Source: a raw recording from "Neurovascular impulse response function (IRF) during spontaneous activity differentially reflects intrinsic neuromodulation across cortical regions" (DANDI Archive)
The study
The authors use widefield imaging of dorsal cortex in awake, head-fixed mice to ask whether the coupling between spontaneous neuronal activity and haemodynamics depends on neuromodulation. Pupil size, whisking and body movement track arousal.

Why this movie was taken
It is one of many resting-state recordings, with no stimulus, not chosen for its content and possibly uneventful. Female Thy1-jRGECO1a mouse with GRAB-NE; windows over both hemispheres, anterior up (the picture may be rotated or mirrored). Left: population neuronal calcium (jRGECO1a). Middle: norepinephrine (GRAB-NE). Right: total haemoglobin, i.e. blood volume, from reflectance. All show the same field as change from each pixel's clip median; brighter is more. Grey ranges: calcium -4.7 to +8.8% dF/F, GRAB -3.0 to +4.2% dF/F, haemoglobin -2.1 to +2.5 uM. The clip covers 54 s (181 frames, 0.3 s apart) of a 10-min, 10 Hz recording; in the middle and right panels every second frame is interpolated. Fluorescence was corrected for haemoglobin absorption, but vessel artefacts can remain; motion and bleaching were not corrected for this clip. Single cells are not resolved; scale not recorded; black is outside the exposed cortex.

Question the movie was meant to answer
How do calcium, norepinephrine and blood volume vary over space and time during spontaneous activity, and how do they relate to each other and to arousal?

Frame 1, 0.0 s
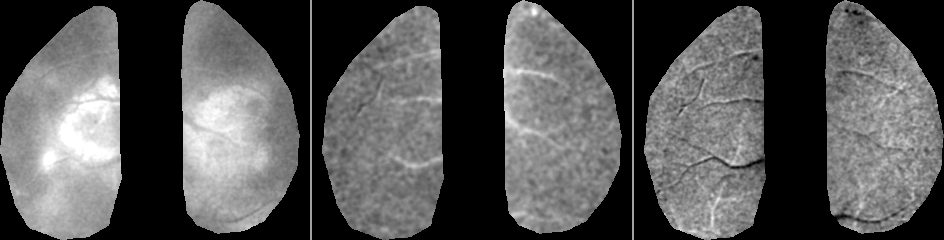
Dorsal cortex in this awake mouse couples three players. Thy1-expressing excitatory neurons, mostly pyramidal cells, carry jRGECO1a, which brightens as spiking raises their calcium; each pixel pools many cell bodies, dendrites and axons. Locus coeruleus axons spread through cortex and release norepinephrine, reported by GRAB-NE, typically rising with arousal. Pial and penetrating vessels set blood volume. In other work, local activity dilates arterioles about a second later, while norepinephrine can constrict vessels and shift neuronal excitability. With no stimulus, the recording asks whether blood volume follows local firing, brain-wide norepinephrine, or both.

At this moment excitatory activity is strong in medial, mid-cortical cortex of both hemispheres, averaging about 7-8% above the clip median on each side. In one hemisphere it forms a bright arc around a less active core, with a separate hotspot posterolateral to it; the opposite patch is only slightly weaker but more diffuse. The rest of cortex is also raised, by about 2-4%. Callosal or shared thalamic input could link the sides. The location suggests limb and trunk sensorimotor cortex, and the accelerometer does report body movement in these opening seconds. Norepinephrine is slightly above its clip median across the parenchyma, with no sign of a surge; its bright lines follow vessels and are probably residual haemoglobin or motion artefact. Blood volume shows no matching patch, consistent with a vascular response that has yet to develop, though one frame cannot establish a lag.

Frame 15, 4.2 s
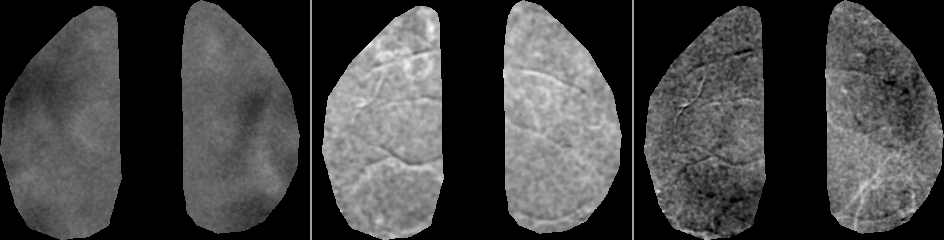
The sensorimotor burst winds down, and a vascular response rises and falls with it. Excitatory calcium in the medial arc comes in two pulses, dipping at 1.2 s and returning to its full height at 1.8 s, then subsides to near its clip median by 4.2 s; the posterolateral hotspot fades sooner. A brief lateral burst, strongest in one hemisphere, flares at 3.9 s and is over by 4.2 s. The accelerometer is highest over the first 2 s and lower over the next 2 s, so the medial activity probably accompanies body movement.

Blood volume rises from 0.6 s in medial and posterior cortex of both hemispheres, most clearly along branching vessels, probably arterioles dilating, while frontal cortex opposite the arc falls. This supports a lagged local response, but it reaches further back than the calcium patch, as shared arterial supply or an arousal-linked input could explain.

GRAB-NE surges across cortex to about +2.7% at 1.8 s, as norepinephrine release with movement would produce, yet medial blood volume stays high, so local drive can outweigh any constriction there. GRAB-NE falls back by 3 s, then rises modestly by 4.2 s as blood volume drops below median in both hemispheres. Noradrenergic constriction is one possibility for that drop; lost neural drive is another. Shifted, paired vessel edges mean this last step may be partly artefact.

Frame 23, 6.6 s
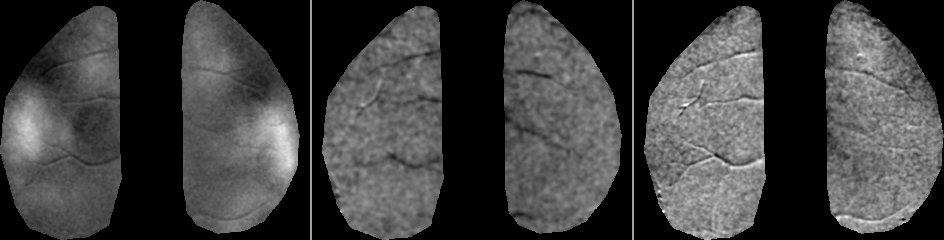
Excitatory activity moves from medial cortex to a lateral, bilateral pattern. A lateral rise at 4.5 s collapses, and calcium sinks below median across much of cortex by 5.4 s. A lateral focus then ignites in one hemisphere at 5.7 s; at 6.0 s the opposite field is bright while the first has dimmed, and both fire together from 6.3 to 6.6 s with weaker medial frontal patches. This probably involves whisker or face somatosensory cortex and connected motor areas, linked by callosal or shared input. Whisking energy and body movement are below their recording medians over these seconds, so active whisking is an unlikely cause; the activity looks internally generated. In other work, barrel cortices influence each other across the callosum during quiet wakefulness but not during whisking (PMC8253780). The earlier medial core stays low, so the burst is selective rather than global.

GRAB-NE instead declines nearly uniformly to below median, while blood volume recovers, posteriorly first by 5.1-5.4 s, then broadly. That recovery precedes the strong lateral burst and lacks its shape, so the burst cannot be its cause. Release from noradrenergic constriction fits, but so does vascular rebound; imperfect haemoglobin correction could exaggerate the opposition.

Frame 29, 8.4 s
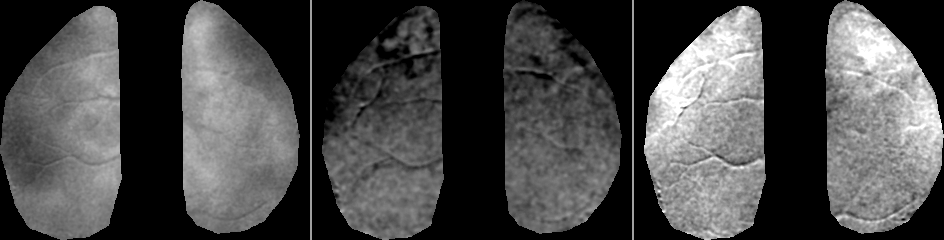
Blood volume now takes on the shape of the neural activity, which it lacked during the earlier recovery. From 7.2 s it rises at matching lateral sites in both hemispheres, about 1.5 s after the first lateral calcium focus ignited. After calcium surges along the anterolateral margin of one hemisphere at 7.2 s, blood volume there climbs, becoming strongest by 8.1-8.4 s. This fits local arteriolar dilation, added to the earlier broad rebound.

Excitatory neurons meanwhile fire in repeated short bursts rather than one sustained event. The lateral focus dominates in one hemisphere at 6.9 s, the other at 7.2 s and the first again at 8.1 s, so the two sides are coupled but not locked. By 8.4 s the lateral activity collapses, calcium lifts diffusely in medial cortex, and blood volume outlasts the firing.

GRAB-NE falls further, most in frontal and lateral cortex where blood volume is highest. Low norepinephrine may favour dilation, but the patchy, vessel-rich frontal loss suggests residual haemoglobin absorption contributes.

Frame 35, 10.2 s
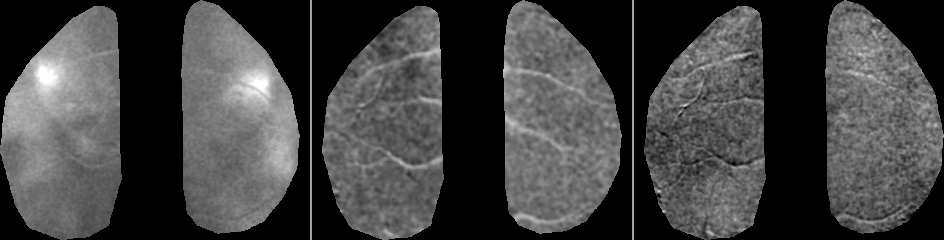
Excitatory activity passes from medial to anterolateral cortex, now nearly mirror-symmetric. As lateral calcium falls below median, medial neurons stay active around 9.0 s, tracing in both hemispheres the arc around a quieter core seen at the start, so this network recurs. Compact paired foci then appear anterolaterally at 9.6 s and intensify to about 8% through 10.2 s, with posterolateral patches joining at 9.9 s. Such synchrony fits callosal or shared thalamic drive; orofacial or forelimb sensorimotor cortex is a plausible source. Body movement and whisking were both raised over 8-10 s, so the medial phase probably accompanies a small movement; the 2-s averages cannot tie the foci to it.

Blood volume stays high frontally until about 9.3 s, then drops below median across much of cortex by 10.2 s, most deeply in one hemisphere. Vessels are thus emptying as neurons reignite: they probably reflect the earlier lateral collapse, and any response to the new foci has yet to appear.

GRAB-NE recovers first posteriorly by 9.0 s, then frontally, returning near median. The posterior rise slightly precedes the main fall in blood volume, hinting at noradrenergic constriction, but interpolation and residual haemoglobin absorption leave that order uncertain.

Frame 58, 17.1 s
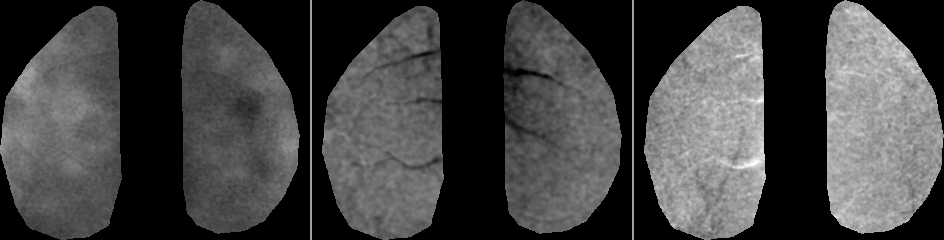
Excitatory neurons fall silent where they had just fired together, then a brief posterior burst breaks a long, mostly low period. By 11.4 s calcium is far below median across frontal and anterolateral cortex of both hemispheres, while posterolateral firing persists, strongest in one; by 12.3 s nearly all cortex is low. Such a trough after a synchronous burst suggests a cortical down state, though withdrawn thalamic drive would look similar. At 13.2 s posterior cortex flares in both hemispheres to about 4%, with weaker medial activity, and is gone on one side by 13.5 s; the accelerometer is raised over 12-14 s, so movement or its visual and arousal consequences could drive it. Later activity is weak: medial patches at 14.7 and 15.9 s with lateral cortex suppressed, a faint arc at 16.8 s, and lateral margins by 17.1 s.

Blood volume stays low to 12.0 s, rises broadly to a peak near 13.2 s and lingers posteriorly to 13.8 s in one hemisphere. The rise starts before the posterior burst, so the burst can only have added to it. Blood volume dips by 15.0 s, then rises almost uniformly by 16.8 s.

GRAB-NE is above median at the 13.2 s peak, so the two are not always opposed, but it reaches about -1.1% at 16.2 s, just before the second blood-volume high. Its vessel lines flip contrast, probably through motion or residual absorption, and are not norepinephrine release.

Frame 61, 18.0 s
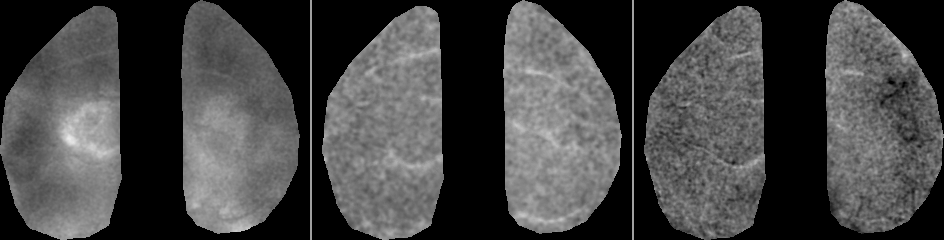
Excitatory neurons in medial sensorimotor cortex fire again, alongside a probable norepinephrine rise and a fall in blood volume. Lateral firing fades by 17.4 s in one hemisphere and soon after in the other. At 17.7 s calcium rises abruptly in medial and posterior cortex on both sides, then concentrates by 18.0 s into the familiar bright arc around a quieter core in one hemisphere, while the opposite side stays diffuse. The burst thus begins broadly and becomes focal; body movement, already raised over 16-18 s, could accompany it.

GRAB-NE climbs almost uniformly, as widespread locus coeruleus release would produce. It had already returned from below median to near median by 17.4 s, while blood volume was still high and the medial burst had not begun, so norepinephrine appears to lead by about one 0.6 s sample. Its vessel lines brighten too, so residual absorption may inflate the later rise.

Blood volume drops below median between 17.4 and 18.0 s, first laterally, and most deeply along anterolateral branching vessels opposite the arc. This loss is too early and wrongly placed to be a dilatory response to the arc. Noradrenergic arteriolar constriction fits, as does withdrawn lateral drive.

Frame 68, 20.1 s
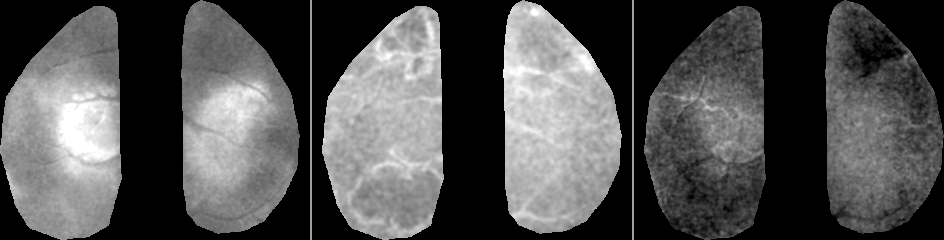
Excitatory firing escalates into a sensorimotor burst as strong as the opening one in one hemisphere and somewhat weaker opposite, while blood volume splits into a preserved centre and a draining surround. The arc stays modest until 18.6 s. From 18.9 s calcium surges along it and into adjacent anterolateral cortex, with a matching patch opposite. It eases at 19.5 s, then rebounds at 19.8 s and largely fills the quieter core. The accelerometer averages more than twice its median over 18-20 s, so body movement very probably accompanies the burst; in other work such fidgets drive much spontaneous neural and vascular activity (PMC8802326).

GRAB-NE is raised across both hemispheres, reaching +1.8% at 19.2 s with a small dip at 19.8 s, consistent with norepinephrine release during movement; the pupil barely changes. Lower frontal and posterior patches, bordered by vessels, partly match low blood volume, so haemoglobin correction may shape them.

Blood volume rises only slightly above median medially from about 19.2 s, and branching vessels over the arc brighten by 19.8-20.1 s, probably arterioles dilating to local firing. Frontal and posterior territories fall to about -1.4 uM in places. Local dilation overriding diffuse noradrenergic constriction fits, and constriction redistributing blood to active areas has been reported elsewhere, though removing noradrenergic neurons can either weaken or strengthen local responses (PMC10923894). Diverted flow could also contribute.

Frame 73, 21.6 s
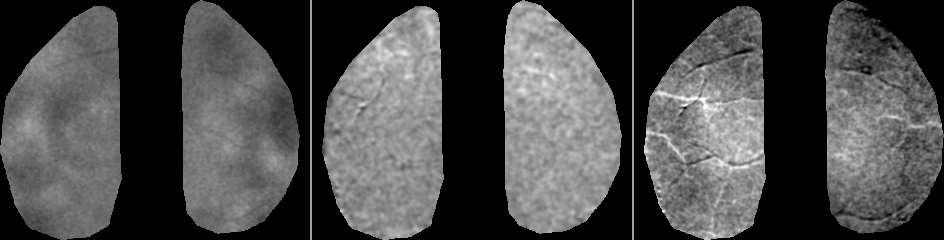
The medial sensorimotor burst ends within a second while the vascular response it probably recruited keeps growing. Calcium peaks around 20.7 s, when it fills most of the core, then retreats to the arc by 21.0-21.3 s. By 21.6 s it has collapsed in both hemispheres, leaving weak lateral and posterolateral foci, so excitatory drive was withdrawn from both sides nearly together.

Blood volume over the former arc climbs from near median to about +1 uM and rises more diffusely and less opposite. Branching vessels brighten well beyond the active patch, as dilation conducted upstream along feeding arteries could produce, though paired light-dark edges by 21.6 s show that displacement contributes. The surround also refills, while frontal cortex opposite the arc lags.

GRAB-NE peaks at +2.8% near 20.4 s, its highest value so far, then falls almost uniformly, remaining about 1.3% above median at 21.6 s. Waning noradrenergic constriction could let the surround recover, as could spreading dilation. The vessel-bordered low patches in GRAB-NE disappear as blood volume returns, strengthening the suspicion that they were haemoglobin artefact.

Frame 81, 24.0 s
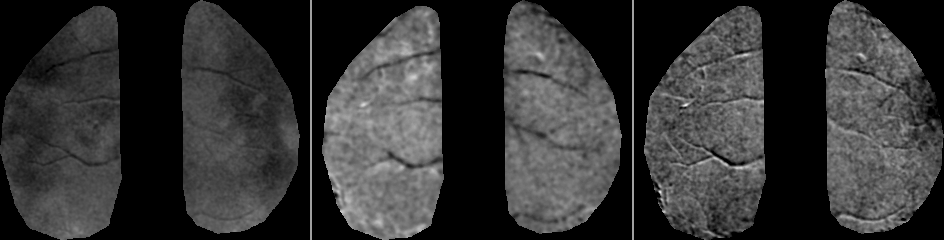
Excitatory activity sweeps around lateral cortex as short bursts, each followed by deep silence. One hemisphere's lateral margin surges at 21.9 s and is far below median by 22.5 s, when the opposite lateral cortex is active; by 22.8 s both are suppressed. Compact anterolateral foci, nearly mirror-symmetric, flare at 23.1 s beside the silent territory, and medial and posterior calcium lifts at 23.7 s. By 24.0 s calcium is low almost everywhere. The burst-then-trough sequence resembles local down states, though withdrawn thalamic drive would also fit.

GRAB-NE rises again through 21.9-22.8 s while blood volume drains from the former medial arc and falls below median by 22.5-23.1 s. GRAB-NE then sinks, and blood volume partly recovers. This fits noradrenergic constriction, but vessel-bordered patches return in GRAB-NE as blood volume falls, so absorption residue contributes. No clear local dilation follows the 21.9 s lateral burst, perhaps because firing was brief or constriction masked it. Sharp vessel lines shared by all signals indicate brain movement.

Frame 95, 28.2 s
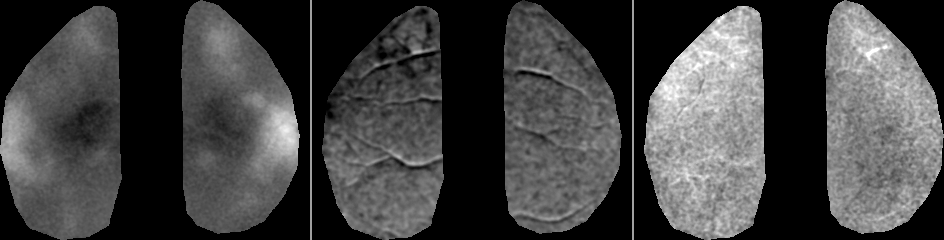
Excitatory cortex returns to its lateral bilateral pattern, much as at 5.7-8.4 s, while norepinephrine wanes and blood volume builds. Paired anterolateral foci flare first at 25.2 s. Posterolateral foci at 25.5 s are followed by strong lateral bursts on both sides at 26.1 s, with paired frontal patches. The fields then take turns: one stays active at 26.7 s, the anterolateral margin of the other fires at 27.0 s, both are suppressed by 27.6-27.9 s, and both fire again at 28.2 s, while the medial core stays low. The layout suggests a linked whisker or orofacial sensorimotor network, but whisking and body movement are near or below their medians, so it appears to be spontaneous activity of the resting animal.

Blood volume rises briefly at 24.6 s, subsides, then climbs from about 26.7 s over both lateral fields, roughly a second after the 26.1 s burst. By 28.2 s the rise is greatest anterolaterally and frontally in one hemisphere, where the margin had fired at 27.0 s. That place and lag fit arteriolar dilation to local firing, added to a wider rise.

GRAB-NE sinks broadly, most frontally. Relief from noradrenergic constriction could help fill vessels, but the patchy frontal loss where blood volume is high again suggests absorption residue.

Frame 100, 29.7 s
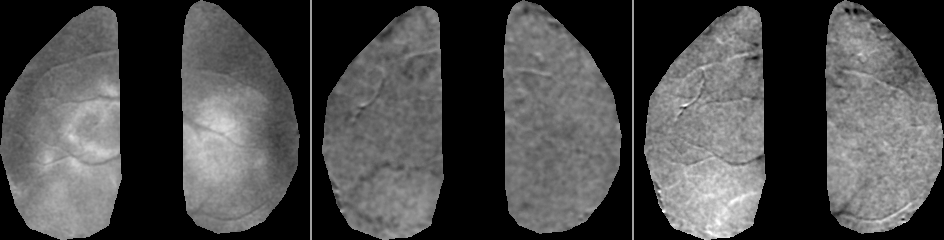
Excitatory activity switches from lateral to medial sensorimotor cortex within about 0.6 s. Calcium lifts broadly at 28.5 s while one lateral field still fires; by 28.8 s both lateral fields are low and medial patches are active on both sides. Posterior cortex joins at 29.1 s, activity dips at 29.4 s, then the arc around its quieter core returns by 29.7 s with satellite foci posterolaterally. The accelerometer rises above its median over 28-30 s after several quiet seconds, so the switch probably accompanies a small body movement, though competition between networks could shape it.

GRAB-NE recovers from below to roughly its median, without the surge that accompanied the 18-20 s burst. Medial recruitment therefore need not bring a large norepinephrine rise.

Blood volume falls from its broad high, most clearly frontally, as lateral drive ends and norepinephrine recovers; either could contribute. From 29.4 s it rises posteriorly in one hemisphere, within about 0.6 s of posterior calcium brightening there, consistent with early local dilation added to an unresolved earlier drive. No clear response has formed over the arc.

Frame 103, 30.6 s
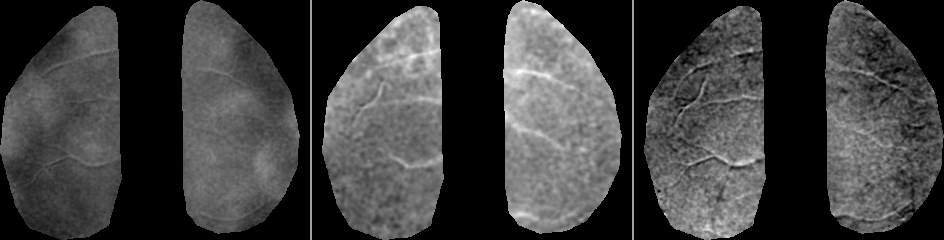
Blood volume peaks behind the medial burst and then drains from much of cortex as GRAB-NE rises. Calcium in the arc fades after 29.7 s, lateral activity in that hemisphere peaks near 30.3 s and weakens, and by 30.6 s a small posterolateral focus remains opposite while frontolateral and posterior territories sink.

The blood-volume rise peaks at 30.0 s, most strongly in posterior cortex of one hemisphere (about 2 uM above median), and extends over medial cortex on both sides, reaching about 1 uM over the arc. That is about 0.9-1.2 s after medial and posterior calcium rose, so it fits arteriolar dilation to that firing, roughly as large over the arc as after the 20 s burst but far briefer: most of it is lost within 0.6 s.

GRAB-NE climbs across both hemispheres, by less than 1%, suggesting modest norepinephrine release, and blood volume falls most frontally and anterolaterally. Noradrenergic constriction fits, as does withdrawn drive. Vessel edges reverse contrast between 30.0 and 30.6 s, suggesting brain movement, and the patchy frontal GRAB-NE excess over low blood volume again suggests absorption residue.

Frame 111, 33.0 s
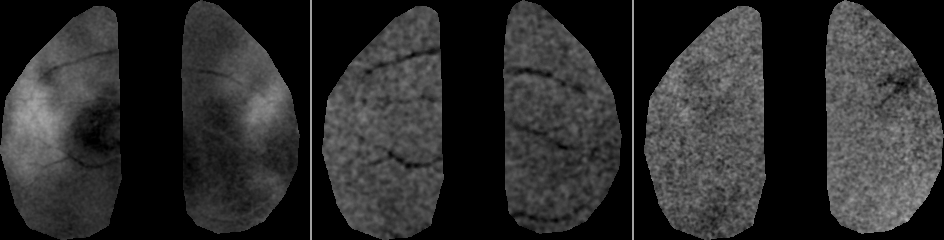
Excitatory cortex passes through a near-global trough and reignites laterally, while norepinephrine and blood volume swing in opposite directions. Frontolateral calcium falls on both sides by 30.9 s; a lateral focus flares in one hemisphere at 31.2 s and small lateral and posterolateral foci follow at 31.5 s. By 32.1 s calcium is low nearly everywhere. Lateral margins recover by 32.7 s and fire moderately at 33.0 s, more strongly in one hemisphere, while the medial core sinks well below median there. Movement and whisking are at or below their medians, so a shared down state followed by spontaneous lateral recruitment would fit.

GRAB-NE stays high to about 31.8 s as blood volume reaches its low, then drops almost uniformly below median by 33.0 s while blood volume refills. That refilling is broad and begins by about the time lateral firing resumes, so the burst is unlikely to be its cause. Relief from noradrenergic constriction fits better, though rebound could contribute. The frontal vessel loops in GRAB-NE fade as blood volume returns, so absorption residue probably exaggerates the opposition. Anterolateral branching vessels opposite the silenced core remain low, so no local dilation has yet developed beside that active focus.

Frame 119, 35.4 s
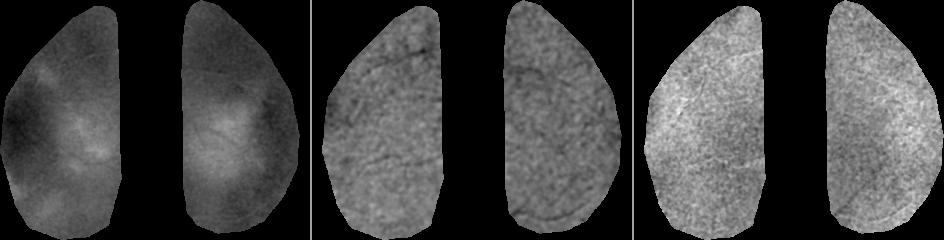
Excitatory activity moves from repeated lateral bursts back to medial cortex, while blood volume still carries the earlier lateral pattern. One hemisphere's lateral field falls well below median at 33.3 s, refires with the opposite field at 33.6-33.9 s, fades, then bursts strongly at 34.5 s while patches opposite are suppressed; the opposite field fires 0.3 s later, at 34.8 s. The two sides are coupled, but not in lockstep. By 35.4 s medial calcium rises on both sides and lateral cortex is silent, repeating the 28.5-28.8 s switch; body movement again averages above its median over these last seconds.

Blood volume keeps filling, most in lateral cortex of both hemispheres, and stays lower over the formerly quiet medial core. The anterolateral vessels that were low at 33.0 s have refilled by 33.9 s. This fits delayed local dilation added to a broad recovery, now outlasting the firing.

GRAB-NE reaches its low near 34.2 s, when reversed vessel edges suggest brain movement, then returns towards median, posteriorly first. Blood volume remains high, so the opposition is not strict; any constriction may lag or be offset by neural dilation.

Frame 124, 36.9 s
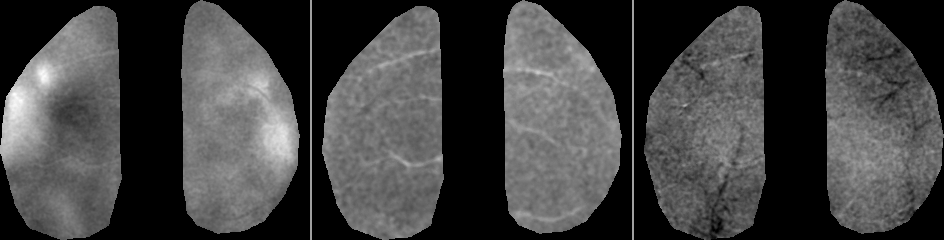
Excitatory neurons fire a brief, strong medial burst, then hand activity to lateral cortex within about 1.2 s. Calcium fills both the arc and its usually quieter core by 35.7 s, more strongly in one hemisphere, but collapses by 36.3 s, far sooner than in the 18-21 s burst. At 36.6 s a trough occupies cortex between the medial and lateral fields; by 36.9 s both lateral fields fire, with a compact anterolateral focus beside each, sharper in one. Body movement averages twice its median over 34-36 s, so the medial burst probably accompanies a short movement, and the lateral recruitment follows as it ends.

GRAB-NE climbs almost uniformly from its 36.0 s low to above median, consistent with renewed norepinephrine release, while blood volume falls from its broad high. The loss is deepest frontolaterally in one hemisphere and along posterior vessels in the other; medial cortex is relatively spared. Noradrenergic constriction partly offset by dilation after the medial burst is plausible, as at 20.1 s. Interpolation obscures which moved first, and the patchy frontal GRAB-NE low at high blood volume again implicates absorption residue.

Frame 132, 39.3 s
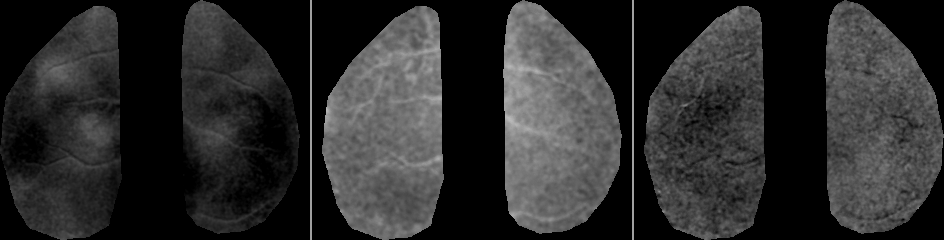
Excitatory cortex runs through another lateral burst, trough and paired anterolateral flare, and ends nearly silent. One lateral field collapses by 37.2 s while the other still fires; both are well below median by 37.8 s. A broad anterolateral and lateral burst then breaks out at 38.7 s, strongest in one hemisphere, and narrows within 0.3 s to near-mirror-image anterolateral foci at 39.0 s, as at 10 and 23 s. By 39.3 s calcium is at a deep low across almost all cortex. Only modest medial patches then stand out, which again resembles a widespread down state or withdrawn shared drive.

Blood volume reaches a low at 37.2 s, then recovers first along the lateral margin that fired longest. Branching vessels there brighten by 38.1-38.4 s, about a second after that burst, consistent with local arteriolar dilation within a broader refill.

GRAB-NE is about 0.5% above median at 37.2 s, falls as vessels refill, then rises again by 39.0 s as blood volume falls, most over medial cortex in one hemisphere. Repeated noradrenergic constriction fits, but these swings are small and vessel lines reverse contrast, so motion and absorption residue may account for much of them. The anterolateral flare has no clear vascular response yet.

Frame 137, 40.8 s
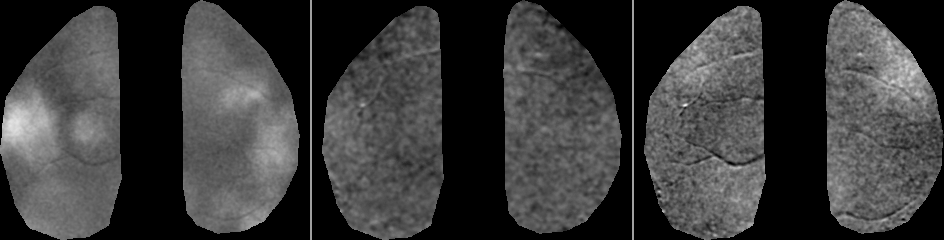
Blood volume now responds where anterolateral neurons have just fired. From 39.6 s it rises at one anterolateral margin, and by 39.9-40.2 s on both sides, roughly 0.6-1.5 s after the paired anterolateral firing of 38.7-39.0 s. The near-mirror layout and the lag fit arteriolar dilation to local firing, though the rise extends somewhat beyond the foci. It begins while GRAB-NE is near its median and medial cortex in one hemisphere is still low in blood, so the rise is regional at first rather than part of the general refill.

GRAB-NE then falls almost uniformly below median by 40.8 s as the rest of cortex refills, again consistent with constriction easing, though shifted vessel edges betray brain movement.

Excitatory neurons leave their trough unevenly. Medial and posterior calcium lifts at 39.6 s while both lateral fields are silent; a posterolateral focus ignites on one side by 40.2-40.5 s, and both lateral fields fire at 40.8 s, too late to drive this refill. The usually quiet medial core is now modestly active inside a dimmer ring, reversing the arc.

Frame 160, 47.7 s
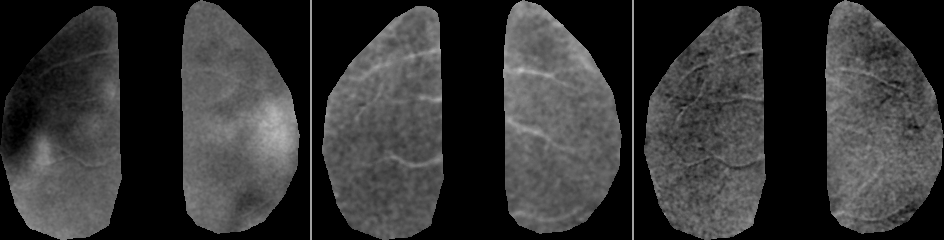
Excitatory cortex cycles through silence and lateral bursts, and its two hemispheres end out of step. By 42.0 s lateral and frontal calcium is far below median on both sides, leaving a weak arc around a silent core. Both lateral fields are active at 43.2-43.5 s; the core stands out from its darker ring at 43.2 s and is above median at 43.5 s, so lateral firing does not always silence it. The main event is a strong bilateral lateral burst at 44.7 s, to about 8% in one hemisphere and 5% in the other, gone within 0.3 s. Lateral cortex then sinks, deeply by 45.9-46.2 s. An anterolateral focus flares in one hemisphere at 47.4 s, and at 47.7 s the opposite lateral field fires while its counterpart is deeply suppressed beside a small posterolateral focus. Local down states, only partly shared through callosal or thalamic input, would fit.

The 44.7 s burst is followed by little local blood-volume rise, perhaps because it was so brief. GRAB-NE recovers from its 42.0 s low to slightly above median at 45.0 s, dips at 46.8 s, then rises again; blood volume moves broadly opposite, by small amounts. Noradrenergic constriction and its release fit, with absorption residue contributing frontally. Posterior branching vessels sharpen through 45.6-46.2 s, before the 46.5 s posterior foci, which therefore probably did not trigger them.

